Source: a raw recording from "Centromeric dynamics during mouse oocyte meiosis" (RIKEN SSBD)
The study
The project collects confocal time-lapses of mouse oocytes on SUMO, PIAS ligases, Sgo2 and PP2A at centromeres, and on centromeric cohesion.

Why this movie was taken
It is one of several recordings of oocytes expressing a dominant-negative PIAS tethered to kinetochores through CENP-C. Here the linker is, by its name, a cleavable Rec8 fragment (Rec8 is a meiotic cohesin subunit); companion movies use a version named non-cleavable (nc), so the two sets can be compared. Left panel: fluorescence, maximum projection of 10 planes 2.6 µm apart; green is mNeonGreen on the fusion, magenta is H2B-mCherry (chromosomes). Right panel: transmitted light, middle plane only. Field 30 µm, 0.119 µm per pixel; 161 frames about 5.86 min apart, 0 to 937.1 min. Time zero is the first frame; the meiotic stage then is not recorded, and no treatment time is given. Whole-field jumps are probably the microscope re-centring. Images are smoothed, gamma 0.8, with one fixed contrast per channel for this movie, so a weak channel may show mostly background; bleaching is uncorrected. The projection hides depth. The recording was not chosen for what it shows and may be uneventful.

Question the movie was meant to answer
In an oocyte with this cleavable tether, how do the chromosomes behave over time, and where and when, if at all, is the green fusion signal detectable?

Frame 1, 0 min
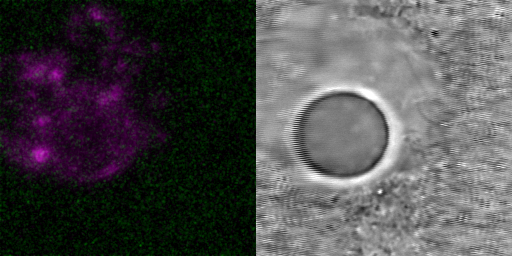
This fully grown mouse oocyte is still in prophase I arrest, with its nucleus, the germinal vesicle, intact. In transmitted light, a large round nucleolus about 10 µm across sits in smooth nucleoplasm beside granular cytoplasm. H2B-mCherry shows loosely spread chromatin rather than compact bivalents; some follows the nucleolar rim, and the brighter clumps there are probably clustered pericentromeric heterochromatin.

When arrest normally lifts, CDK1 activation breaks down the nuclear envelope, the nucleolus disperses and the chromosomes condense into 20 bivalents. Each holds two homologues joined by chiasmata, which Rec8 cohesin on the arms stabilises. Kinetochores attach to the spindle, and separase then cleaves arm Rec8 so homologues part at anaphase I. Sgo2 and PP2A shield centromeric Rec8, keeping sister chromatids paired until meiosis II.

The experiment places a dominant-negative PIAS, a SUMO ligase, at kinetochores through CENP-C, presumably to disturb local SUMO modification. If the Rec8 linker works as its name implies, separase could release the tethered part at anaphase; whether the tag would leave with it depends on the construct's layout, which is not given.

No mNeonGreen foci rise above the speckled background, so the fusion is not detectable at centromeres yet. It may be absent, scarce or too diffuse to see.

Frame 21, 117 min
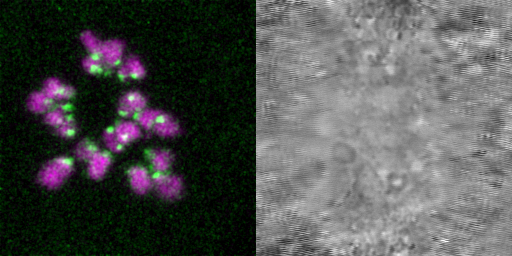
The oocyte has left prophase arrest and, by 117 min, is in prometaphase I. Its nuclear area still had a boundary at 41 min, with a smaller, blurred nucleolus; by 47 min the boundary was gone and only a nucleolar remnant of about 3 µm was left, so the envelope broke down around then, consistent with CDK1 activation. H2B-mCherry chromatin, first strung out as threads, thickened into rods by 76 min and then short, separate bodies, presumably bivalents.

The mNeonGreen fusion is just detectable as foci at 47 min, plain by 53 min, and brightens until about 80 min, often at rod ends, as expected for telocentric mouse centromeres. A start with breakdown suggests that a cytoplasmic pool gained access to kinetochores. The half-hour build-up suggests gradual loading, to which mitotic-type phosphorylation promoting CENP-C binding or chromatin compaction could contribute.

The chromosomes now surround a clear centre, with many foci facing inward and arms outward. In other mouse oocytes, chromosomes spread like this over a growing microtubule mass; here the spindle is unlabelled. No metaphase plate has formed.

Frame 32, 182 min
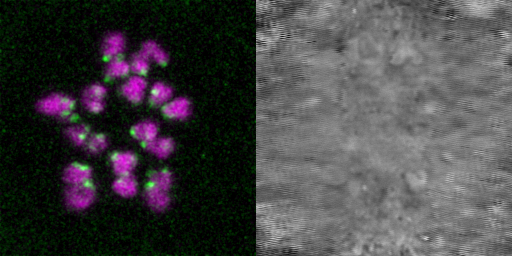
The oocyte stays in prometaphase I, about two hours after envelope breakdown, and its chromosomes sort themselves without congressing. Clusters of bivalents at 117 min loosen into mostly separate, compact bodies, while the whole array remains roughly 20 µm across and forms no plate. Individual bivalents shift by a few micrometres; one strays outward around 152–158 min, and a body near that position lies closer to its neighbours by 170 min.

The mNeonGreen fusion stays on centromeres, about 40 foci throughout, but its total signal on the chromosomes falls by roughly a third. This slow, even fading fits bleaching or a shrinking supply of fusion better than separase cutting, which should still be inactive. Many foci continue to face inward with arms outward, and several bivalents carry two foci on the same inner edge rather than at opposite ends. This suits lateral or unstable kinetochore attachments around a spindle, like the prometaphase belt described in other mouse oocytes. However, if the spindle axis points toward the viewer, the projection would hide stretching between homologous centromeres, so biorientation cannot be judged here.

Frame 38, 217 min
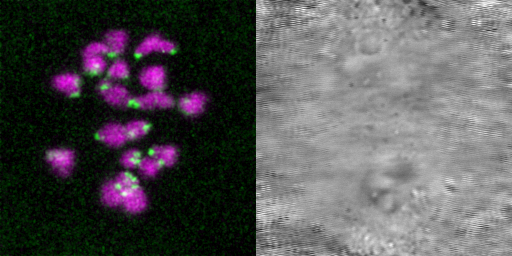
The oocyte is still in prometaphase I, but some bivalents now seem to be coming under tension from opposite sides. Near the middle of the array, a body with mNeonGreen foci on opposite flanks from 193 min lengthens by 217 min, its foci moving from roughly 3 to 6 µm apart, although a neighbour may overlap it. A curved bivalent at the edge also carries foci at both ends. These two stretch along similar directions, hinting at a spindle axis partly in the image plane, so biorientation can now be judged tentatively for a few bivalents.

Attachment is probably uneven and still changing. The clear centre breaks up as bivalents move inward and regroup, while one cluster keeps its foci inward and arms outward. At 217 min a body lies apart from the rest, either displaced or newly within the imaged depth. No plate forms.

The fusion remains centromeric and homologues have not separated into two sets, giving no sign of separase activation.

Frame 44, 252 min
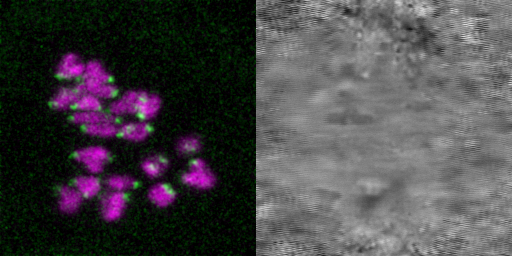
The oocyte is moving toward biorientation in late prometaphase I, and its spindle axis is becoming readable. From about 228 min, more bivalents carry mNeonGreen foci on opposite flanks, and by 246 min several lie side by side in a loose column, stretched along roughly the same direction. Their kinetochores are probably being pulled toward opposite poles while chiasmata hold the homologues together.

The apparent 6 µm stretch at 217 min did not last: what seems to be the same bivalent had foci about 4–5 µm apart at 223 min, so overlap probably exaggerated it, but its opposed foci persist.

Alignment remains uneven. Several bivalents lie to one side of the column, some with foci grouped on one face, probably not yet stably bioriented. One outlier, distant at 234–246 min, appears about 3 µm closer to the column at 252 min, with foci toward its neighbours, consistent with kinetochore-led congression.

The column is still gapped and no tight plate exists. The fusion stays centromeric, with no anaphase separation.

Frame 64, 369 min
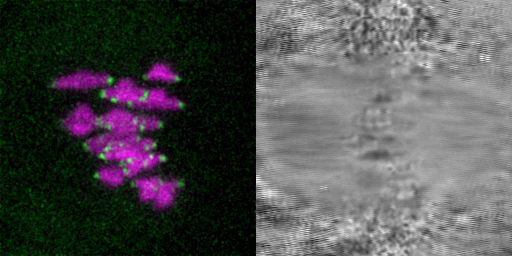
The oocyte has built a bipolar spindle and drawn its chromosomes to the middle, entering a loose metaphase I-like state about five hours after envelope breakdown. Congression was quickest between 269 and 293 min: three bivalents outside the column at 269 min, showing that the approach seen at 252 min was not final, had joined it by 293 min. Two bodies still flanking it at 310 min no longer stood apart by 328 min.

Many bivalents now lie parallel, with mNeonGreen foci at opposite ends. One stays stretched to about 6–7 µm, presumably because chiasmata resist opposing kinetochore pulls. Transmitted light supports this axis: a granule-poor, faintly streaked zone, probably the spindle, runs the same way.

Alignment has not tightened further. The column grows slanted and staggered by 351–369 min, so bivalents probably still shift along the spindle, or the spindle is tilting. The fusion remains centromeric and homologues stay joined, giving no sign of separase activity.

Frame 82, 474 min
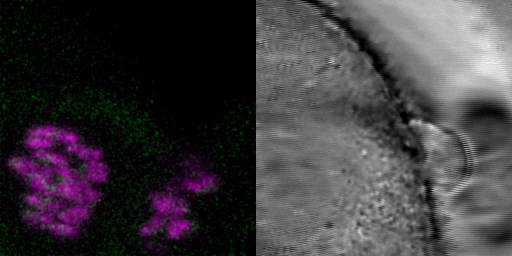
The oocyte has entered anaphase I between about 463 and 474 min, some seven hours after envelope breakdown. The bivalents formed a more compact plate by 404 min, then appeared spread out at 439 min, probably because the spindle tipped toward the viewer rather than because alignment failed. The oocyte surface came closer to the spindle, consistent with migration to the cortex, which in mouse oocytes depends on actin.

By 474 min two chromosome sets lie about 14 µm apart: one inside the oocyte, the other at the cortex beside a membrane bulge, probably the nascent first polar body. APC/C has presumably activated separase, which cut arm Rec8. The cortical set looks smaller, but may extend beyond the imaged depth, so unequal segregation cannot be inferred.

The mNeonGreen foci, which had already faded by about half during meiosis I, dim by roughly another half at 474 min. They do not vanish: many weak foci still mark the retained set. H2B-mCherry is also somewhat dimmer than at 463 min, so depth contributes. Partial cleavage of the Rec8 linker fits the timing, but anaphase-linked CENP-C changes or sharing of centromeres between two sets would too.

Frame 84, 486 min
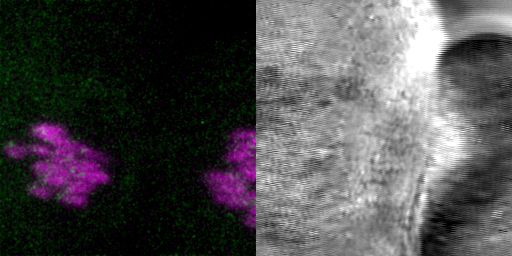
The oocyte is completing homologue separation and driving one set into what is probably the first polar body. The sets move from about 14 µm apart at 474 min to at least 20 µm at 486 min, while the chromosome-free gap between them widens from roughly 4 to 11 µm. This is fast, and probably reflects spindle elongation along with outgrowth of the bulging cortex. The outer set, which straddled the oocyte edge, now overlies the rounded body outside it. A contractile ring has presumably begun to pinch there, but its closure cannot be seen.

The retained set gathers from about 13 to 10 µm across. One chromosome facing the midzone at 480 min no longer stands out by 486 min, and no laggard remains in the gap. The outer set now looks larger though cut off by the field, so its small size at 474 min was probably a depth or orientation effect.

The mNeonGreen foci stay weak but present on the retained set, and some are visible on the outer one; their brightness does not change through 486 min, although H2B-mCherry recovers slightly. The fusion was therefore reduced at anaphase rather than removed. Partial release by separase could explain this, as could anaphase-linked CENP-C changes.

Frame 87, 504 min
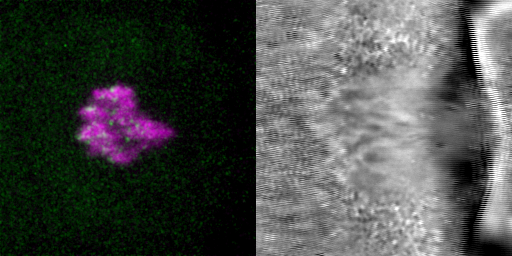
The oocyte is pinching off the first polar body while the retained homologues stay inside. In transmitted light, dark clefts deepen on either side of a cytoplasmic neck, consistent with a contractile actomyosin ring squeezing the spindle midzone. The two sides still look connected, so complete closure cannot be claimed. The gap between the sets barely widens by 492 min, suggesting that rapid separation is ending; the outer set then leaves the field.

The retained chromosomes pack into a tapered mass, with one point still directed toward the neck. Streaks seen there in transmitted light fall inside this chromatin mass and end at its tip, so they are mostly chromosome arms drawn out behind the leading centromeres, not proof of midzone microtubules.

The weak mNeonGreen foci become more distinct: their brightness is unchanged until 498 min and about 45% higher at 504 min, while total fusion signal on the chromatin does not rise above its 486 min level. Packing of the chromosomes and a better focal depth, shown by brighter H2B-mCherry, can explain this, so rebinding of new fusion as separase activity falls is possible but not needed.

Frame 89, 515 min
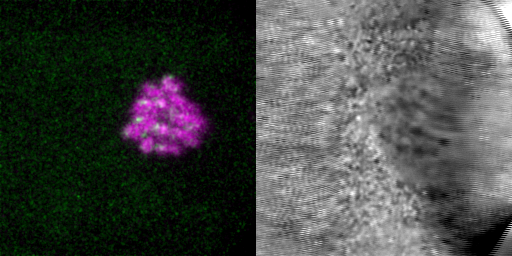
The oocyte is gathering its retained homologues into one compact set as anaphase I ends. The point that trailed toward the neck at 504 min becomes blunt by 510 min and is gone by 515 min, shortening the set from about 12 to 10 µm along the division axis while its width hardly changes. This favours late-gathering arms or a late chromosome over a persistent bridge, although rotation could also foreshorten the point. H2B-mCherry remains lumpy and dense, so the chromosomes have not visibly decondensed.

Dark streaks in transmitted light coincide with the H2B-mCherry mass and run along the division axis, so they are probably the chromosome arms themselves, still lying lengthwise. The clefts are no longer clear, so neck closure cannot be judged. The chromosomes shift about 5 µm outward, but the granule-poor zone and the oocyte edge shift with them, so this is mostly whole-oocyte movement or re-centring.

Weak mNeonGreen foci persist without brightening. Their presence in successive frames shows that some fusion remains on centromeres, but does not tell retained from newly bound protein.

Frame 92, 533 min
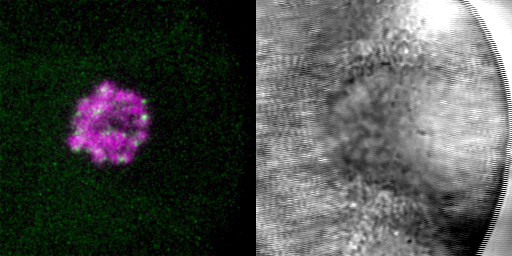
The retained chromosomes have stopped gathering and take on a rounded, ring-like outline, probably as the oocyte passes from meiosis I into assembly of the meiosis II spindle. The set changes from triangular at 515 min to nearly round by 533 min without shrinking below about 10 µm. An H2B-mCherry-poor area, first uneven at 527 min, becomes a central gap by 533 min. Rotation to face the viewer is a good explanation: chromosome arms that showed as lengthwise streaks in transmitted light at 515 min appear as dots by 521–533 min, as if seen end-on, and a late-anaphase set may already have been hollow. Microtubules regrowing among the chromosomes could also push them outward, much as inferred in prometaphase I.

H2B stays dense and lumpy, giving no sign of an interphase nucleus. The mNeonGreen signal on the chromatin rises by roughly 40% from 515 to 533 min while H2B hardly changes, with several foci on the outer rim and others beside the gap. This allows some fusion recruitment, although centromeres turning toward the objective could add to it. The polar body's connection cannot be judged.

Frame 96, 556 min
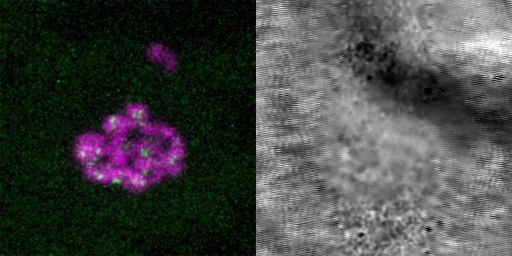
The retained chromosomes keep spreading and loosening from one another, as expected in early meiosis II, when CDK1 activity normally rises again without an interphase and microtubules reassemble among the dyads. The set grows only from about 10 to 11 µm by 551 min, then widens to about 13 µm by 556 min, with lobes and several H2B-mCherry-poor gaps between chromosomes. This growth, beyond the earlier change of outline, favours real spreading, although rotation may contribute. No metaphase plate has formed.

The mNeonGreen fusion marks about 20 foci, some near the interior, which stand out better as the chromosomes part. They are not brighter than at 533 min, and the total fusion signal on the chromatin falls slightly, so this interval gives no evidence of further kinetochore loading; whether neighbouring foci are sister centromeres cannot be resolved.

A dim chromatin body, barely visible at 551 min and about 4 µm long at 556 min, lies beyond a dark band that is probably the oocyte–polar body boundary. It is probably polar body chromatin entering the imaged depth, rather than a chromosome ejected from the set, and carries no detectable fusion foci.

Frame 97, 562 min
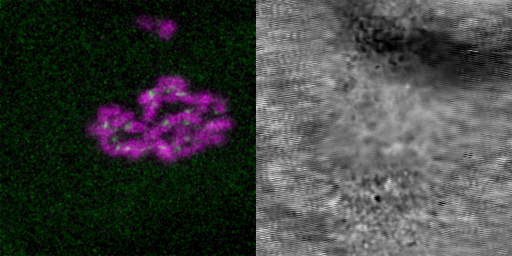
The retained chromosomes spread further in early meiosis II, now chiefly along one direction. The set lengthens from about 13 to 17 µm roughly parallel to the oocyte–polar body boundary, while its depth away from that boundary stays near 10 µm. H2B-mCherry resolves into curved strands of chromosomes around larger gaps, probably because regrowing microtubules push or slide the dyads apart as a new spindle forms. Four micrometres in six minutes is fast, so tilting of a flattened array toward the viewer could contribute. The elongated outline is not a metaphase plate, as chromosomes remain spread through its depth.

Many mNeonGreen foci persist along the strands, including interior ones, without clear brightening. This supports continued centromeric fusion after anaphase, whether retained or reloaded.

Beyond the boundary, the chromatin body now shows two lobes. It and the boundary shift outward together with the retained set, largely whole-oocyte movement or re-centring, so it remains best explained as polar body chromatin.

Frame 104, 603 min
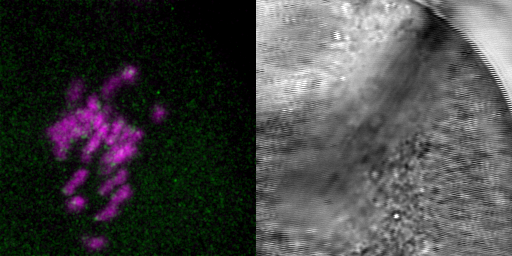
The oocyte now appears to be assembling a bipolar meiosis II spindle, with chromosomes aligning along it but not yet forming a plate. The array first elongates to at least 20 µm by 568–574 min, two strands flanking a gap, supporting microtubule-driven spreading at 562 min. By 586–592 min it breaks into short rods lying mostly parallel. Transmitted light shows matching streaks in a granule-poor zone beneath the polar body side, probably spindle fibres parallel to that boundary.

More chromosomes pack centrally by 597–603 min, suggesting partial congression, but several bodies remain scattered on both sides. Unstable attachments would explain this; so would early loss of sister cohesion, and these rods cannot be assigned as dyads or single chromatids.

Weak mNeonGreen foci persist on many chromosomes, some at rod ends as expected for telocentric centromeres, without returning to their meiosis I prominence. The presumed polar body chromatin is no longer visible by 574 min; later outliers near the streaked zone probably belong to the oocyte, though some cannot be traced between frames.

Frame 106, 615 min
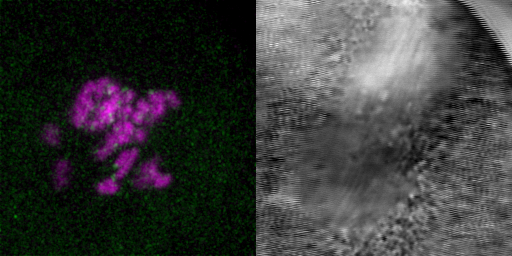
The oocyte is drawing its chromosomes into a more compact but lopsided array in meiosis II prometaphase, and still forms no plate. The array shortens along its long direction from about 20 µm at 603 min to 18 µm at 609 min and 14 µm at 615 min, while chromosomes crowd into one dense mass, with shorter groups and separate bodies trailing from it. Kinetochore pulling and chromosome sliding probably gather them, but the spindle also seems to be turning: its streaks in the granule-poor zone become steeper, and the rods lose much of their parallel order by 615 min. Tilt could therefore account for some of the shortening and crowding.

Alignment stays incomplete. Two dim bodies beside the main array at 615 min probably lie near the edge of the imaged depth; other outliers cannot be traced reliably.

Weak mNeonGreen foci persist on many chromosomes, including inside the mass, so the fusion remains centromeric. Chromosomes have not parted into two sets, giving no sign of anaphase II; whether sister cohesion is intact is still unresolved.

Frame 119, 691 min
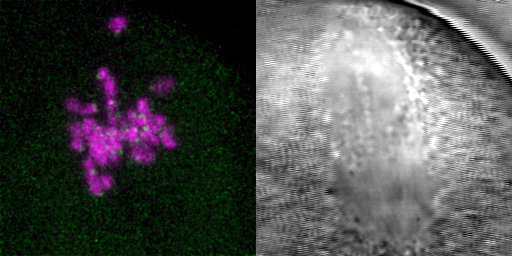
The oocyte has built a long bipolar meiosis II spindle, yet its chromosomes do not hold a stable metaphase plate. The granule-poor spindle zone turns until about 656 min, then stays roughly 25 µm long, with streaks along its axis and most chromosomes near its middle. Smaller bodies recur toward both ends. The array spans about 22 µm at 627 min, draws in to 15 µm by 656 min, then stretches to about 21 µm by 668 min and remains that long at 691 min. The crowding at 615 min was therefore temporary, and tilt alone cannot explain the continued scattering.

Kinetochores probably gain and lose balanced attachments, letting chromosomes move along the spindle. Small outliers would also fit single chromatids after early loss of sister cohesion, but pairing cannot be resolved and individual bodies cannot be followed.

Weak mNeonGreen foci persist in the central mass and on some outliers, so the fusion remains centromeric. With most chromosomes still central, there is no coordinated anaphase II.

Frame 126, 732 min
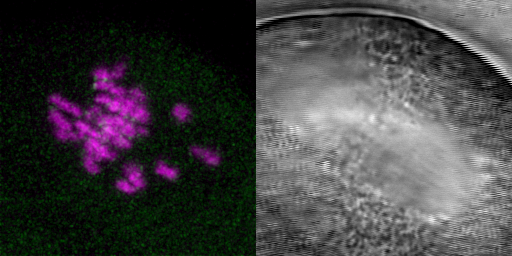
The meiosis II oocyte makes a second, brief attempt at alignment and loses it, while its spindle turns to lie more nearly along the nearby cortex. By 703 min most chromosomes form a band about 7 µm deep with rods parallel to the axis, but outliers remain on both sides. By 715 min bodies are scattered over roughly 22 µm. The streaked zone then swings toward a diagonal by 726 min while the oocyte edge hardly moves, suggesting that the spindle itself is rotating. At 732 min most rods have realigned with the new axis, with at least four bodies left toward one pole.

Kinetochores evidently still engage microtubules, yet many chromosomes lack stable balanced attachment. Outliers do not all point the same way: one carries its mNeonGreen focus at the poleward end at 726 min, but another at 720 min has its focus facing the central mass. Simple pulling of single chromatids from the nearer pole therefore cannot explain them all, and dyads with unresolved sister centromeres remain possible. Foci look weaker at 732 min, in one frame only, so loss cannot be inferred. There is still no coordinated anaphase II.

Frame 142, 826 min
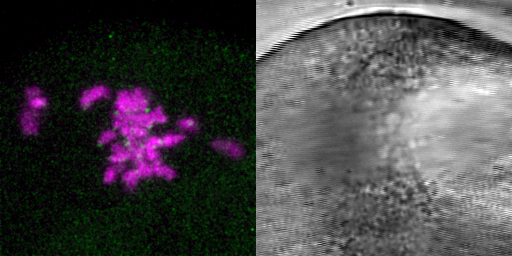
The oocyte steadies its meiosis II spindle lying along the cortex, yet its chromosomes still do not all hold at the equator. The spindle rotation seen at 732 min ends: by 761 min the streaks run roughly parallel to the nearby surface and largely stay so, along a zone nearly as long as the field or longer. Most chromosomes then form a central band 8–10 µm deep, many rods lying along the axis, while separate bodies recur toward the poles. They lie mostly toward one pole at 750–791 min, mostly toward the other at 797–820 min, and toward both at 826 min, when they span about 26 µm. Because the scatter continues after rotation stops, spindle turning cannot be its main cause. Poleward bodies fit single chromatids that cannot biorient, or dyads with unstable attachments; their number and side vary, and none can be followed reliably.

mNeonGreen foci are distinct again by 750 min, so their weakness at 732 min was transient. Many lie within the central band, with rods extending outward. That band has not split into two sets, so there is still no coordinated anaphase II.

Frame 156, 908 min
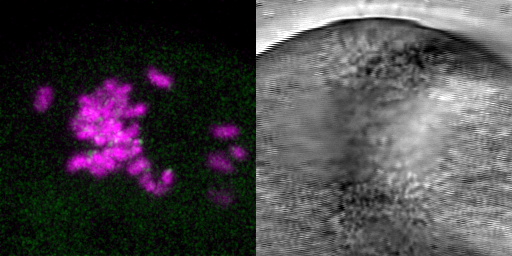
The oocyte remains in meiosis II, with most chromosomes central and a persistent minority off the equator; seven hours after anaphase I, it still shows no coordinated anaphase II. This suits the metaphase II arrest that normally awaits fertilisation in mouse eggs, which Emi2 maintains by restraining APC/C, although the arrest itself is not tested here.

The spindle zone stays along the cortex. Rods reach outward on both sides at 896 min, and the central mass looks more compact at 908 min, too briefly to count as stable alignment. Outliers appear mainly toward one pole at 838–879 min and the other by 908 min, but the central mass and oocyte edge also shift within the field, so bodies may simply have left or entered view.

Some outliers carry an mNeonGreen focus at one end, and at 879 min one faces the equator. That fits attempted congression or attachment to the far pole, rather than simple pulling toward the nearer one. Weak foci persist without a lasting change; single chromatids and dyads remain indistinguishable.

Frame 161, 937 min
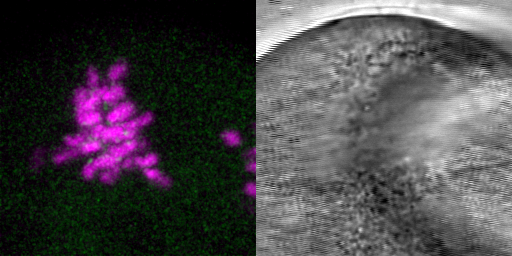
The oocyte actively returns stray chromosomes to its meiosis II equator, though incompletely. The upper poleward outlier on one side merges with the central mass by 925 min. On the other, two probable single rods, one near the cortex and one deeper, travel about 4–6 µm to the mass by 937 min, while it hardly shifts, so re-centring cannot explain this.

Both rods carry an mNeonGreen focus at the leading end at 931 min. The cortical rod seems first to swivel that end from facing away at 908 min, suggesting kinetochore-led congression, by motors or pulling from the far pole. This strengthens the earlier suggestion, but single chromatids and dyads could both do it. At least three bodies remain poleward; another dims, probably leaving the imaged depth.

The recording ends without anaphase II. Over the movie, the fusion appeared around envelope breakdown, faded slowly through meiosis I, dropped by about half at anaphase I without disappearing, and stayed weak through meiosis II. Separase release could contribute to the drop, but companion oocytes with the non-cleavable linker dim after anaphase I too, so this pattern alone does not show cleavage.

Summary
The oocyte completes meiosis I and enters meiosis II, but never holds all its chromosomes at the second equator. It starts in prophase I arrest, with an intact nucleus and nucleolus (0 min). Its envelope breaks down between 41 and 47 min, chromatin condenses into bivalents, and the mNeonGreen fusion loads onto centromeres, brightening until about 80 min. Attachments mature slowly: bivalents surround a clear centre until about 200 min, then many stretch along a shared axis by 369 min, presumably as kinetochores pull homologues held by chiasmata. Anaphase I begins between about 463 and 474 min, probably through separase cutting arm Rec8. Homologue sets move at least 20 µm apart by 486 min and a polar body pinches off. Fusion foci, already fading through meiosis I, drop by about half at 474–498 min without vanishing, then recover partly and briefly (504–533 min). The retained chromosomes take a ring-like outline (533 min), spread, and join a new spindle by about 603 min. Most then stay central, while others scatter poleward or return until 937 min, without coordinated anaphase II.

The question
The movie answers the descriptive question largely, but not the role of cleavage. Chromosomes align loosely and homologues separate in meiosis I (369, 474–486 min). In meiosis II, alignment stays incomplete (615–937 min). The fusion is undetectable at 0 min, centromeric from 47–53 min, often at bivalent ends (369 min), weaker but still present at 474–486 min, and weak until 937 min. Partial loss at anaphase I fits separase cleavage, but three companion oocytes with the non-cleavable linker also dim after anaphase I, to roughly half or less, so bleaching, depth, CENP-C changes or sharing of centromeres between sets must be considered. Misalignment is not a fixed result of this tether: of two other cleavable-tether oocytes, one aligned its meiosis II chromosomes well and one scattered some. Two non-cleavable oocytes aligned; a third was still scattered when its recording ended early in meiosis II. No untethered control was compared, and pairing of sister chromatids is unresolved.

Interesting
1. Fusion foci dim at anaphase I, partly recover within about an hour and dim again as the chromosomes spread. The time course is fairly certain; its cause is not. Two non-cleavable oocytes also dim and then recover as their chromosomes pack together, so compaction, depth or ordinary kinetochore remodelling may matter more than cleavage and rebinding. Photoconverting the fusion before anaphase, with a separase sensor, a tagged CENP-C reference and the non-cleavable tether imaged at the same settings, would separate old from new protein.

2. Chromosomes remain scattered along a bipolar meiosis II spindle for over five hours. Scatter is clear and varies between oocytes with the same tether; its cause is not known. Single chromatids after early loss of centromeric cohesion, or dyads with unstable attachments, could both explain it. Chromosome spreads with centromere counts, Rec8 and Sgo2 staining, and untethered controls would distinguish them.

3. Two stray rods return at 908–937 min with a fusion focus leading, and one seems to swivel first. This suggests kinetochore-led congression, with moderate confidence given the projection. Faster three-dimensional imaging with labelled microtubules and CENP-E inhibition would test whether this motor drives it.

